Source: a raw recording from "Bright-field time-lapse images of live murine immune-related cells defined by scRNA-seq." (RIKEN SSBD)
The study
The depositors filmed single live mouse cells, isolated each with an automated cell picker, and assigned its type by single-cell RNA sequencing. One set covers three cell lines (T cell, leukemia, hematopoietic progenitor); another covers primary blood CD4+ T, CD8+ T and B cells.

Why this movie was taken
It is one recording of many in a collection that pairs label-free images of individual cells with sequencing-defined types; it was not chosen for a particular event. It shows one cell typed as the T cell line, from the three-line set, apparently imaged as a mixture (inferred from the file name). No treatment or control is recorded; medium, temperature and substrate are unknown. Greyscale bright field, Nikon Ti2-E, 20x objective, one focal plane; brightness is optical contrast and depends on focus, not a reporter. 30 frames, 1 min apart, 0 to 29 min. The field is a 32 x 32 µm crop, enlarged 4x to 0.08 µm per pixel (original 0.32 µm), with fixed contrast and no frames dropped or averaged. The crop appears re-centred on the cell in each frame (inferred), so travel across the dish cannot be read.

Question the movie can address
What do the outline, size and internal texture of this cell look like over 29 min, and do they change?

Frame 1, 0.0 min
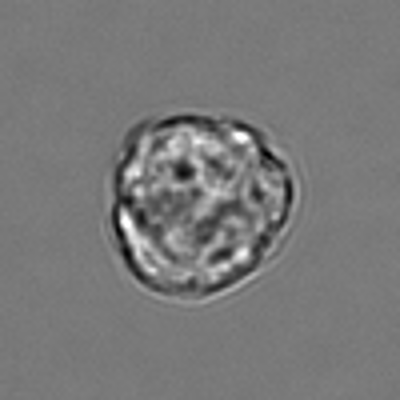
This is a single cell of a T cell line, a cultured, proliferating lymphoid cell whose large nucleus is normally wrapped in a thin shell of cytoplasm holding mitochondria, vesicles and ribosomes. Beneath its membrane, an actomyosin cortex keeps a suspended cell round through tension; where the cortex weakens or detaches, pressure can push out a bleb, and where actin polymerises, the cell can extend a ruffle or a leading edge. The recording asks how steady this outline and interior are over 29 minutes in an unlabelled cell, where contrast comes from refractive index and focus.

At the start the cell is about 14 µm across, much larger than a typical resting blood T cell (roughly 6–8 µm) and in keeping with a growing line. It is rounded but not relaxed into a smooth sphere: it bulges on one flank beyond a shallow indentation, and a small notch interrupts the opposite side, so cortical tension is probably uneven. It shows no long protrusion or division furrow. Its sharp, continuous edge suggests an intact membrane. Curved boundaries inside the rim may trace the nuclear envelope, and the compact dark body could be a nucleolus, vesicle or lipid droplet; one focal plane cannot decide.

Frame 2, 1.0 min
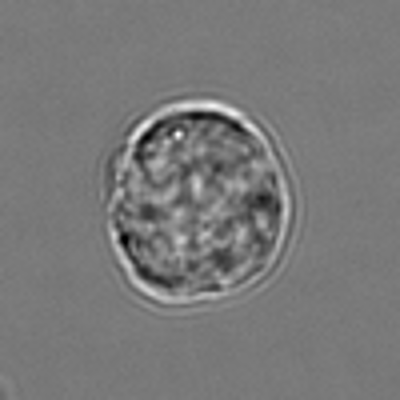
The cell has probably evened out its cortex within a minute: the flank bulge and its neighbouring indentation have merged into a smoother, slightly oval contour. In other cells a bleb swells for about 10-30 s and is pulled back by its rebuilt, contracting cortex over 1-2 min (PMC4632591), so a shallow bulge could just be withdrawn in this time; a small roll of the cell, presenting another profile, would look similar. On the opposite flank a faint, thin lobe lies just outside the main rim, where a fainter smear was already visible at the start. It may be a shallow bleb or a ruffle; two frames cannot separate these.

The rim has flipped from dark to bright and the interior contrast has softened, which points to a shift in focus, so the apparent lengthening of about 1 µm is not evidence of swelling. For the same reason, the loss of the compact dark body and the appearance of a small bright granule near the cell edge need not mean that organelles moved or changed. The cell remains continuously bounded, with no division furrow.

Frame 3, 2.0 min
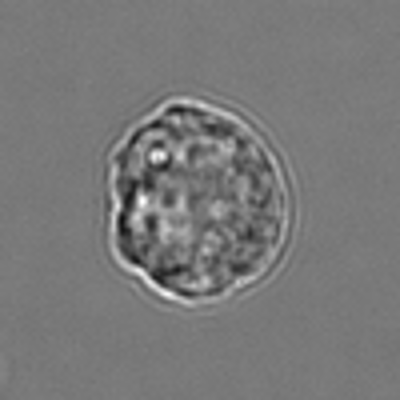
The cell's cortex is unsettled again, and mostly on one side. The flank that carried the faint lobe now undulates in shallow bulges and indentations, while the opposite flank keeps a smooth arc. The rim is bright in both frames, so a focus change alone is a weak explanation. Local actomyosin contraction beside weaker or freshly polymerising patches would produce this relief within a minute. The smoothing at 1 min was therefore at most brief, not a lasting relaxation. The lobe is no longer separate from the rim: it may have been a low bleb or ruffle absorbed into the contour, although a roll of the cell could also change the profile.

The bright granule, if it is the same one, lies about 2 µm away and looks larger, with a dark surround. It is probably a vesicle or lipid droplet, shifted by cell rotation or transport; its apparent growth may only be defocus. Overall size is nearly unchanged, arguing against marked swelling.

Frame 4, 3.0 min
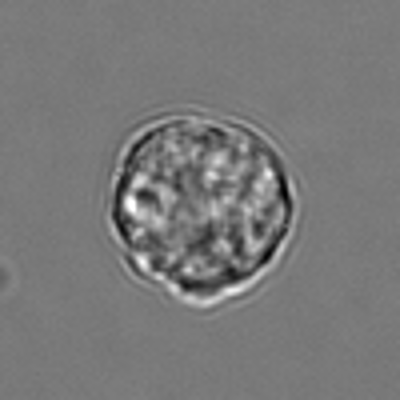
The cell has probably drawn much of its uneven flank back under tension, leaving active relief mainly at one end. The shallow bulges beside the former granule have given way to a nearly round arc, and the cell is about 1 µm shorter along its long axis with its width almost unchanged. That fits cortical rounding better than overall shrinkage, although a roll or focus shift could contribute. The bulge between the two indentations at the remaining uneven end seems to persist, now narrower and blunter, with a thin fold or lobe beside it. It could be a low bleb or an actin-rich ruffle; nothing here shows which, or that the cell has polarised for migration.

The ringed granule is no longer identifiable. A bright spot nearer the membrane may be a neighbour already visible earlier, so loss from the focal plane or rotation is likelier than the granule dissolving or being secreted.

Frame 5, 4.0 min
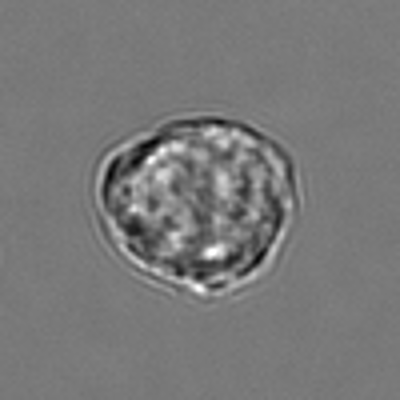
The cell has redistributed its shape rather than its size. It is about 1 µm longer across its former short axis and about 1 µm shorter along the other, leaving its projected area almost the same, so swelling or shrinkage is unlikely. The round flank beside the earlier bright spot now pushes out as a broad, smooth shoulder, set off by a shallow indentation, while the bulge at the uneven end has flattened to a small peak with a fold beside it.

Beneath the shoulder lies a granule-poor pocket, bordered inward by an arc of bright granules. Organelle-poor cytoplasm pushed into a weakened stretch of cortex, as in a low bleb, would look like this, as would a broad actin-driven lobe. The arc might follow the nuclear edge. The internal pattern has also changed almost completely, so a roll of an already lopsided cell remains a strong alternative. The rounding at 3 min was, like that at 1 min, not a lasting state.

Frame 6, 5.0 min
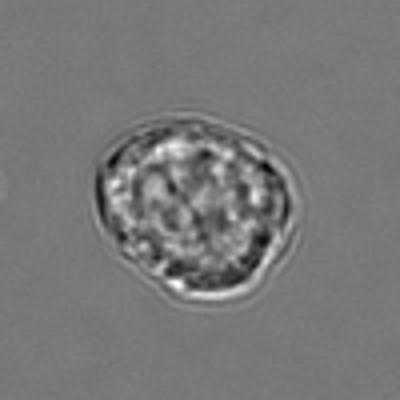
The cell has probably shifted its protruding region from one stretch of cortex to another. The shoulder seen at 4 min has lost its indentation and blended into a continuous arc, and the space beneath it is narrower and no longer clear of texture. At the formerly peaked end, a broad, smooth bulge now lies between two notches, with a granule-poor crescent under its membrane and a thin fold or lobe beside it.

A bleb or broad actin-driven lobe being drawn back on one side while a weaker patch yields elsewhere would give this exchange within a minute. Projected size has barely changed, which fits cytoplasm being redistributed rather than water being gained.

If the bright spot at the notch and the granule arc are the same structures as before, both have turned the same way by roughly 15°. A small roll may therefore contribute, but in-plane turning of that size could not carry the shoulder to the new site.

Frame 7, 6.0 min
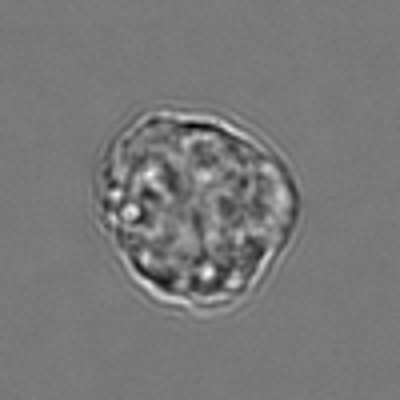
The cell pushes its margin out at new places and this time gains profile. The flank beside the broad bulge has advanced by roughly 1 µm, filling one of its bounding notches and leaving only a small nick, while the notch on the other side persists. A blunt shoulder over granule-poor cytoplasm now rises at the opposite end. The cell is about 1.5 µm longer across this axis and only about 0.5 µm narrower along the other, so its projected area rises by some 7-10%, more than a simple exchange of length for width. Yielding cortex at both ends explains much of this; flattening, a roll or the lighter, refocused rim could supply the rest, so a gain in volume is not shown.

Bright granules now lie in the crescent that was nearly free of them. Organelles mixing into a bleb or lobe as its cortex rebuilds could do this, but the interior pattern has changed almost everywhere, so a roll or focus shift is at least as likely.

A bright, dark-bordered granule near one flank resembles the one at 2 min. If it is the same vesicle or droplet, it had merely left the focal plane.

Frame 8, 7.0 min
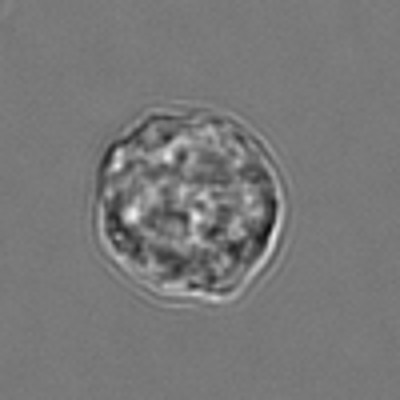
The cell has drawn in the flank that bulged beyond the persistent notch: that side is now a nearly even arc, and the notch is only a shallow flattening. The cell is nearly 1 µm narrower across this axis and about 1 µm shorter along the other, so the extra profile of the previous minute is gone. The cortex regaining tension over a bleb or lobe would do this, although a focus shift may contribute, and so rapid a return is poor evidence for lost volume. The broad bulge has shrunk to a low peak, and the shoulder opposite persists, now bounded by a shallow dip on either side, so relief remains scattered around the cell rather than building into one leading edge.

A bright granule lies almost where the dark-bordered one lay at 6 min. If it is the same vesicle or droplet, a large roll is less likely, unless the axis passed near it. Its lost border suggests a slight focus shift, which could also hide the granules formerly beneath the bulge, so their disappearance need not mean transport.

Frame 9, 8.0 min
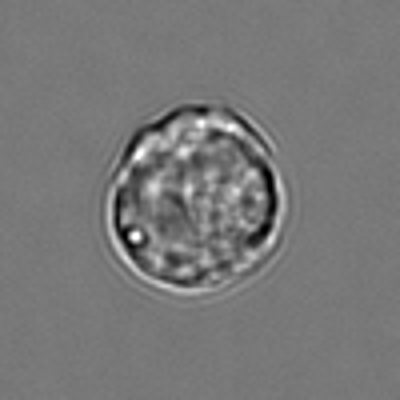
The cell keeps its relief at the end that carried the shoulder, but in a new form. The shoulder and its paired dips have given way to two low bulges meeting at a shallow dip. Beside them, a thin crescent about 1 µm deep lies between the outer edge and an inner dark arc. A flat bleb lifted off its old cortex could look like this, as could a ruffle or fold seen edge-on. The opposite end, which held a low peak between flatter stretches, is now a smooth arc running into an equally round flank beside the granule, so a bleb or low lobe there was probably drawn back under actomyosin tension while the shoulder end kept yielding.

The cell is about 0.5 µm narrower, too little to show volume loss given the altered rim contrast.

A compact, dark-ringed granule now sits against the membrane, about 2 µm from the bright one at 7 min. If it is the same vesicle or droplet, the stable position I noted then did not last, making roll plausible again; a fainter granule nearby coming into focus is equally likely.

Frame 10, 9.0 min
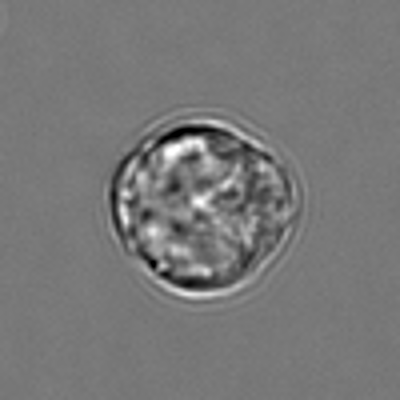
The cell has again traded relief between stretches of its cortex. The end with two low bulges is now a smooth arc, while the flank that was evenly round pushes out as a broad, blunt bulge between two flattened stretches. The cell is about 1 µm shorter along one axis and nearly 1 µm longer across it, so cytoplasm was probably redistributed without clear volume change.

The new bulge is filled with fine texture rather than clear, so it does not look like a freshly inflated bleb. A broad lobe carrying organelles with it, or an existing bulge rolled into profile, fits better. On the opposite flank, a thin, low lobe between two small notches encloses bright granules outside an inner dark arc, perhaps the nuclear edge or a fold.

The ringed granule is gone. A dark patch with a bright speck lies about 3 µm along the membrane, but its identity is uncertain. With the interior pattern almost wholly changed, roll or refocusing remains likely.

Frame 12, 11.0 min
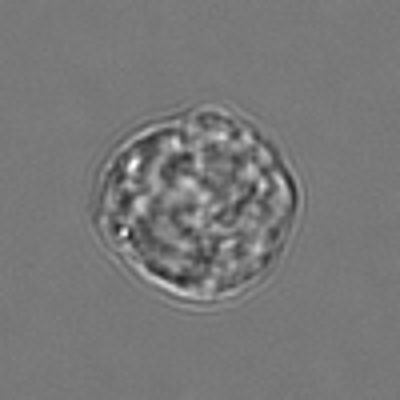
The cell is rebuilding its relief at new sites, and this time it is not a simple exchange of width for length. A low peak at 10 min becomes, by 11 min, a rounded knob about 3 µm wide with a notch at one base. Its fine texture suggests a bleb already filled with cytoplasm or a small actin-supported lobe. The broad bulge seen at 9 min has meanwhile blended into the contour, and the thin lobe opposite has widened to a blunt corner.

Both axes are over 1 µm longer, partly because of these protrusions. Flattening or modest swelling is possible, but the faded rim points to a focus change, so volume gain is unproven.

A bright granule, probably the speck in the dark patch at 9 min, advances along the membrane for two minutes, and a neighbouring streak shifts the same way; both cover roughly 35-40°. From 9 to 10 min a branched bright feature near the cell centre also appears to turn the same way, by about 20°. That favours a partial turn of the whole cell over transport of one organelle, and somewhat over cortical flow, though the centre can no longer be matched confidently by 11 min. The knob rises largely in place, so turning alone would not explain it.

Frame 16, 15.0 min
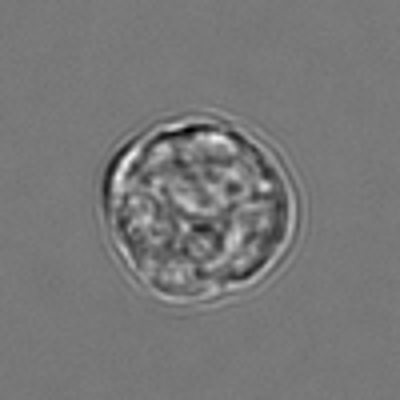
The cell keeps remodelling its cortex and ends this interval rounder, but not at rest. The knob is drawn into the contour within a minute, and much of the extra width is lost with it, so the enlargement at 11 min was probably protrusion or profile rather than swelling. At 13 min a sharp cleft about 1-2 µm deep cuts one flank beside a broad, blunt bulge. By 14 min it has opened into a nearly straight edge, far too briefly and one-sidedly for a division furrow. Uneven actomyosin tension, or two neighbouring lobes meeting and then merging, would explain it.

By 15 min only a shallow dip remains, further round the margin. A bright granule near the membrane shifts the same way between 14 and 15 min, so partial roll may contribute if it is one vesicle or droplet. Curved boundaries now cross the interior, perhaps nuclear folds or the nuclear edge, though a focus shift could have revealed them.

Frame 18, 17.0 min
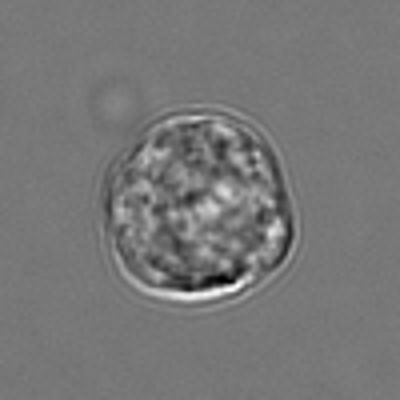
The cell probably keeps pulling its cortex in unevenly, this time ending in a lopsided, blunt-cornered profile with no clear gain in size. The shallow dip seen at 15 min is replaced a minute later by a compact, very strong dark-bright pair at nearly the same site. By 17 min this contrast runs several micrometres along a smooth, rounded edge. A membrane fold or small lobe pressed against the body and then spreading would fit, as would a steep edge turned into profile; bright field cannot show that actin or myosin has gathered there.

Beside this edge, the cell pushes out a blunt shoulder containing bright granules, while the flank above it straightens. A shallow notch on the opposite side lasts through both minutes. The curved internal boundaries vanish by 16 min, so the nuclear reading remains unproven. Two central bright patches stay roughly in place afterwards, perhaps the same structures, which makes a large roll less likely during the last minute.

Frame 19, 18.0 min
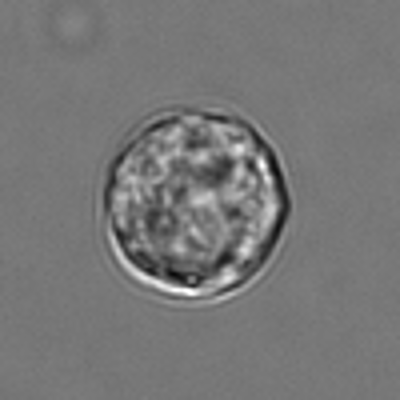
The cell has drawn most of its lopsided profile back into a rounder one, leaving a single blunt corner. The shoulder seen at 17 min and the straight flank above it are now two gently curved stretches meeting at that corner, and the notch on the opposite side has smoothed out. Regained cortical tension with one stretch lagging would do this within a minute. The cell is at most about 0.5 µm narrower, so shrinkage is not shown.

The strong-contrast edge has shifted along the margin away from the shoulder, while the corner sits further round in the opposite direction. If these are the same features, simple in-plane turning cannot explain both; reshaping or an out-of-plane roll could. Under the corner lies a thin, granule-poor layer, perhaps cytoplasm beneath a slightly lifted cortex, although the darker rim suggests that focus contributes.

A tiny ringed granule, probably a vesicle or droplet, now appears near the strong edge. With much of the internal texture changed, refocusing or roll is likelier than new formation.

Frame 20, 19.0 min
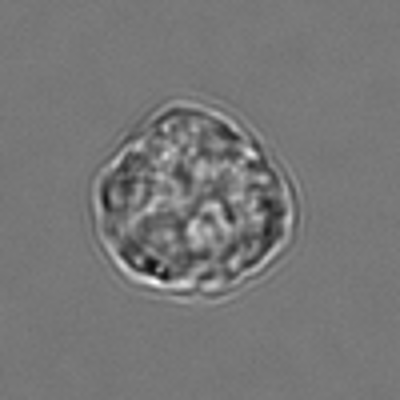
The cell has lost its rounder profile within a minute, and its relief now spreads around the margin: a blunt peak, two broad side bulges, flattened or slightly dented stretches between them, and a small notch opposite the peak. Uneven actomyosin tension, with weaker patches yielding beside contracting ones, would give this shape. The single corner left at 18 min has broadened into one of the side bulges. The cell is about 1 µm wider across the bulges and about as long as before, but the rim has turned from dark to bright, so a focus change prevents reading this as swelling.

The small ringed granule, if it is the bright speck now in a dark patch, has moved nearly 3 µm (roughly 25°) along the membrane. A bright spot elsewhere near the margin may have turned the same way by less, so partial roll or cortical flow is plausible; an in-plane turn alone would not create the new peak. A bright inner arch, perhaps a nuclear fold, is clearer now, possibly through refocusing.

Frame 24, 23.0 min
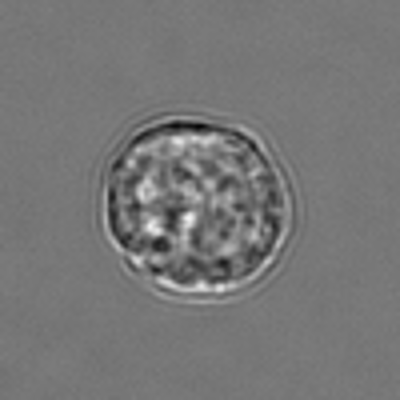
The cell keeps yielding and retightening locally, then ends rounder. By 20 min its peak and broad side bulges have been drawn in, leaving a small pointed lobe on one flank and a straight edge opposite. A blunt bulge rises near that edge at 21 min, and at 22 min a smooth, granule-free lens about 2-3 µm long lies under its corner. Cytoplasm without organelles beneath a detached cortex, as in a small bleb, fits, though a clear lobe or fold would look alike. By 23 min it is gone, probably pulled back, and only a thin fold and notch remain on the other flank.

The inner arch stays nearly in place from 19 to 22 min while the outline changes, so reshaping rather than a large roll dominates then. A nuclear fold remains plausible but unproven. The arch is lost by 23 min, when roll or refocusing may contribute.

Both axes end about 1 µm shorter, back near the starting size; retracted bulges and focus can explain this without water loss.

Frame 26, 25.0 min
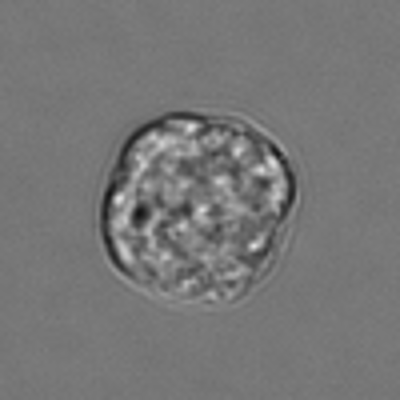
The cell has left the rounder state of 23 min by yielding at a new stretch of cortex. By 24 min a broad lobe stands out from one flank, with a dark arc along its inner side that continues the cell's former round edge and a notch at its far base. A bleb lifting off its old cortex would look like this, though an actin-driven lobe or fold remains possible. By 25 min the arc is lost, the lobe is a blunt bulge with bright granules close to its membrane, and the notch has opened into a concave stretch beside a thin outer crescent. Cortex rebuilding and organelles mixing in would fit.

A compact dark body, if it is one vesicle or droplet, moves nearly 2 µm per minute around the cell, about 40° in total. The bulge and notch shift the same way by less from 24 to 25 min, so partial roll or cortical flow probably contributes.

Both axes are up to about 1 µm longer, but the bulge and a focus shift prevent reading this as swelling.

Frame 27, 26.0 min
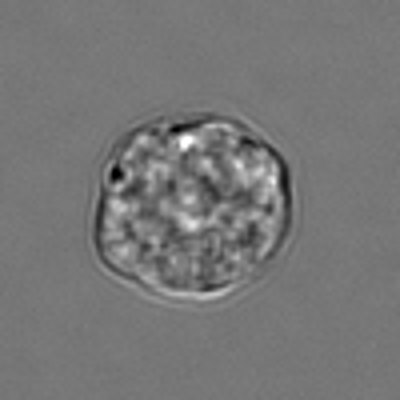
The cell has probably drawn its blunt bulge back under cortical tension. That flank is now an almost even arc, and both the concave stretch and the thin crescent beside it have gone. This fits the bleb-like cycle suggested at 25 min, although refilling of the hollow or a roll would look similar. Elsewhere the cortex stays uneven, with a low shoulder and shallow dip on the opposite flank. The cell's longest diameter, from the smoothed side to this shoulder, stays near 17 µm, and overall size changes by no more than about 0.5 µm. The contour has therefore been remodelled without clear loss of volume.

A compact dark body, now bright-ringed, sits against the membrane. If it is the one seen before, it moved nearly 4 µm, outward as well as around the cell. However, a small dent already marked this spot at 25 min, so a deepened fold is an alternative. A bright granule under the neighbouring membrane, if the same, moved only about 1 µm, which argues against simple in-plane turning; out-of-plane roll or local transport remains possible.

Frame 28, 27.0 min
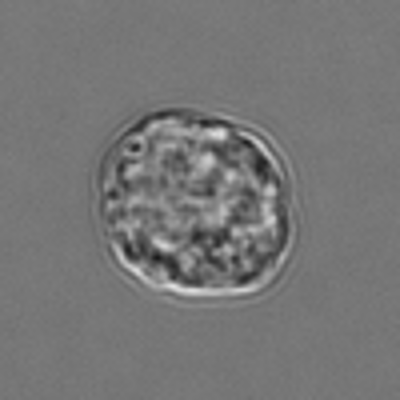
The cell, or at least its peripheral layer, has probably turned as a unit this time. Its compact dark body and the bright granule under the neighbouring membrane both move about 2.5 µm the same way, some 20-25° around the cell. A dark edge segment and a dark patch further along the margin fit the same turn. This shared shift favours in-plane rotation or cortical flow over separate transport of one organelle. The central texture cannot be matched well enough to tell those two apart.

The dark body is now fully ringed and sits inside the margin, with no dent beside it, so a vesicle or droplet is likelier than the deepened fold I offered at 26 min.

Turning does not account for the whole outline. The low shoulder and dip have given way to flatter stretches, and a blunt corner has appeared, so the cortex probably still tightens unevenly. Overall size is almost unchanged, and the brighter rim suggests a focus shift.

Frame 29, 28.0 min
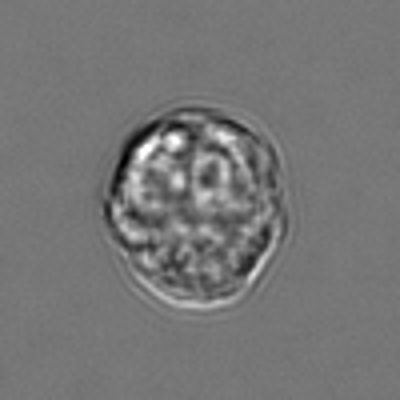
The cell has redistributed its volume again. It is about 1 µm longer along one axis and about 0.5 µm narrower across it, with no gain in projected area, so swelling is unlikely. The end that was flattened at 27 min now bulges as a broad dome full of fine granules, bordered on one side by a straight flank that meets a blunt corner. Cortical tightening along the flanks, pushing cytoplasm toward a yielding end, would do this within a minute.

The coarse granular texture stays toward that end in both frames, suggesting organelle-rich cytoplasm beside an off-centre nucleus. Opposite it, two rounded outlines appear, one enclosing a dark centre. They could be nuclear folds and a nucleolus, or defocused vesicles; with no furrow, they do not indicate division.

The ringed dark body is gone. A bright, dark-bordered granule about 30° around the margin could be the same body with its contrast reversed by focus, but other landmarks do not clearly support continued turning.

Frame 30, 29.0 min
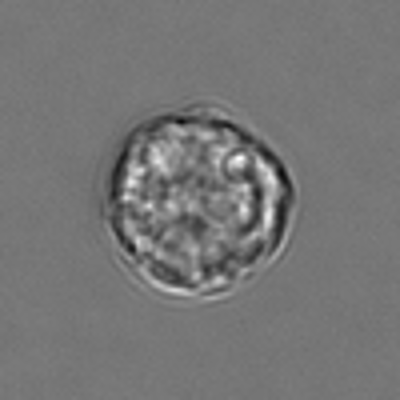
The cell has drawn in its broad dome and yielded on the flank beside it, ending near its starting size. It is about 1 µm shorter along its long axis and only about 0.5 µm wider across it. Cortical tension probably pulled the dome back, while a roll or focus shift may also contribute; the shortening alone does not show water loss.

That flank now rises to a blunt peak, with a bright, granule-poor layer between its membrane and an inner dark arc. A bleb lifted off its old cortex would look like this, as would cytoplasm beside the nuclear edge. A faint, thin lobe also lies outside the rim nearby.

A ringed granule, probably a vesicle or droplet, lies over 5 µm from the bright one at 28 min, so its identity is doubtful. The paired outlines have gone, leaving their nuclear reading unsupported.

Over 29 minutes, the cell's cortex never settles for long, yet the cell shows no sustained swelling, lasting leading edge or division.

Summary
This T-line cell probably holds its shape by balancing actomyosin cortical tension against internal pressure and local protrusion. That machinery is known from other cells; here only its likely effects are visible. The cell starts about 14-15 µm across with uneven flanks, then repeatedly yields at one stretch of margin while tightening at another. By 5 min a broad bulge lies over a granule-poor crescent. A textured knob rises by 11 min and is drawn in within a minute. A cleft at 13 min opens by 14 min without becoming a furrow. A clear lens-like lobe appears at 22 min and is gone at 23 min, when the cell is rounder. A lobe at 24 min seems to fill with granules by 25 min and flattens by 26 min, as a retracting bleb would. Landmarks turn together at 9–11 and 26–27 min. The cell ends near its starting size with a blunt peak, having neither divided nor kept a leading edge.

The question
The movie answers partly. It is clear on outline: the cell stays compact and continuously bounded, but its pattern of bulges and dips is almost wholly renewed each minute (mean correlation between successive outlines about 0.15, near zero after two minutes), so the steps between frames are not resolved. Size shows no sustained trend: the diameter of a circle of equal projected area, taken at the outer fringe, stays between 14.9 and 16.3 µm. It is largest at 1–2 and 6 min, when the rim is lighter, so focus probably adds to it; the longest diameters, about 17 µm, come with oval or bulging profiles. Volume itself is not measured. The interior remains granular, but its pattern rarely matches between minutes. The movie cannot fully separate organelle movement from roll or refocusing, because it has one focal plane and the rim contrast changes (0 versus 1 min). Three other T-line cells from the dataset also reshape, but keep more of their outline from minute to minute (correlations 0.4–0.6), so this restlessness need not be typical.

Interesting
1. The cell raises lobes that first look granule-poor or bounded by an inner dark arc, then textured or absent (22–26 min; a similar layer at 29 min). These could be blebs, which in other cells swell in 10–30 s and retract over 1–2 min as their cortex rebuilds (PMC4632591). Confidence is moderate for transient lobes, low for blebs. Film membrane and F-actin markers every 1–2 s. Inhibiting myosin II should suppress blebs; reducing Arp2/3, which provokes blebbing in primary T cells while disrupting lamellipodia (PMC7028084), should not.

2. The cell's relief keeps moving to new sites without settling into one front. This could mean cortical instability without stable polarity, perhaps from weak adhesion or handling stress. A leukemia-line cell from the same set was strongly elongated and protrusive, so such recordings can show polarised shapes. Confidence is high that sites change, low on cause. Compare adhesive and non-adhesive surfaces, add chemokine, and check viability and temperature.

3. Landmarks shift together at 9–11 min (two peripheral ones by roughly 35–40°, perhaps with a central feature) and at 26–27 min (several by roughly 20–25°). Whole-cell rotation or cortical flow could do this; confidence is moderate for the shared shifts, low for which. Fast z-stacks with nuclear and cortical labels would tell: rotation carries the nucleus along, cortical flow need not.

